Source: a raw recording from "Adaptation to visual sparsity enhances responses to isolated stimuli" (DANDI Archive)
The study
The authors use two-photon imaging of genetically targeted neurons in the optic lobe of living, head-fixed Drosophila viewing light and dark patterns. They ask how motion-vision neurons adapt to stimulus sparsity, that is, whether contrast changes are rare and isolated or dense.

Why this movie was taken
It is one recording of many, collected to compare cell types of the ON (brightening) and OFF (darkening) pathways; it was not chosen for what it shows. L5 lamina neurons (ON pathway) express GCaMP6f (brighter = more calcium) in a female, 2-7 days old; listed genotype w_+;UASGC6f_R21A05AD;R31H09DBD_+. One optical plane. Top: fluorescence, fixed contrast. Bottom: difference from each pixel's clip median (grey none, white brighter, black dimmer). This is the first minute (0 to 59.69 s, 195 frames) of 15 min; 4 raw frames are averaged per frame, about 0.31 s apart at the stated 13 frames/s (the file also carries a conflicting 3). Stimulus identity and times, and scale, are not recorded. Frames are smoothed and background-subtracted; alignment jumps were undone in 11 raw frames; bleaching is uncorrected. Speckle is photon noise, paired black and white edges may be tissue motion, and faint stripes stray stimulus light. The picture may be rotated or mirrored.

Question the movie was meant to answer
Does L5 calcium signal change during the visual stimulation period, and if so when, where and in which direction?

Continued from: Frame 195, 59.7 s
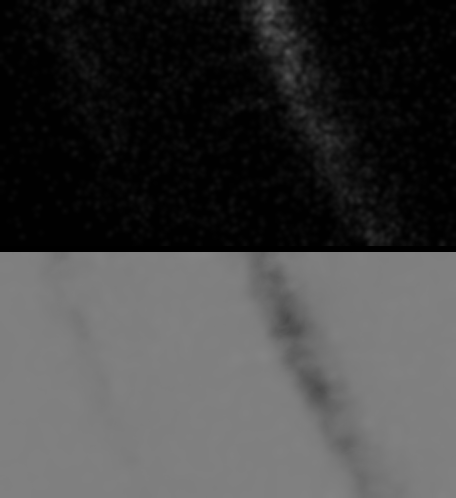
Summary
L5 neurons carry signals from lamina to medulla, one per visual column, without direct photoreceptor input (PMC5991427). From other work, darkness keeps L1 releasing glutamate, which is thought to inhibit L5, and brightening lifts that inhibition so calcium can enter. Here GCaMP6f reports calcium in two bands of merged arbors, probably two medulla layers. The strong band begins low at 0 s and rises within a second. From 4.2 to 18 s it cycles seven times at about 2.05 s, in all columns at once, while background speckle, probably stray screen light, rises and falls with the same rhythm. It then stays at about a third of its median until 24 s. Four brief surges follow, at about 28.0–28.6, 38.5–39.4, 46.8–47.4 and 56.3–56.9 s, each passing along the columns; the first and fourth run one way, the second and third the other. Calcium drains after each, and the last low ends near the starting level. The faint band follows nearly all of this in proportion, often a fraction of a second later. Whole-field flashes and then bright features crossing the eye in alternating directions probably drive L5 by silencing L1, but neither the stimulus nor L1 is seen.

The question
Largely answered. L5 calcium clearly changes during the minute, in both directions and in both bands. It is low at 0 s, around 19–24 s and at 59.7 s, peaks every two seconds from 4.6 to 16.6 s, and surges near 28, 39, 47 and 56 s; 47.4 s beside 59.7 s shows the contrast best. Sideways movement is small outside 31.1–31.7 s and cannot explain the changes. A second fly's first minute shows the same rhythm, the same pause and surges within about a second of these, in the same alternating order, so the responses are almost certainly locked to a shared stimulus. The speckle rhythm supports higher calcium in light. Without stimulus times, the movie cannot prove that brightening caused each rise, or test adaptation to sparsity.

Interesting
1. Calcium waves cross the visible columns in about 0.4 to 0.7 s and reverse direction, whereas the earlier flash responses start together. This is what a retinotopic map should show for moving bright edges and for whole-field flashes. I am confident of the order and reversal, and fairly confident of the cause. Logged edge directions would settle it.

2. The strong band falls below its median about 2.2 and 1.3 s after the first and fourth waves, but about 3.7 and 2.8 s after the second and third, which run the other way. Residual calcium entry or returning inhibition may depend on what the screen shows after each direction; GABAergic C2 and C3 neurons also contact L5 (PMC13211874) and could contribute. Confidence is moderate, because movement affects some frames. Repeated logged edges, with and without silencing L1 or C2/C3, would test it.

3. The faint band responds almost as strongly in proportion as the strong one, but often peaks 0.3 to 0.6 s later and stays raised longer after the 39 and 47 s waves. Calcium may be handled differently in the two layers of the same cells. My confidence is moderate for the timing and low for the cause, as dimness and focus limit it. Volumetric imaging of single labelled L5 cells with a calcium-insensitive reference marker would help.

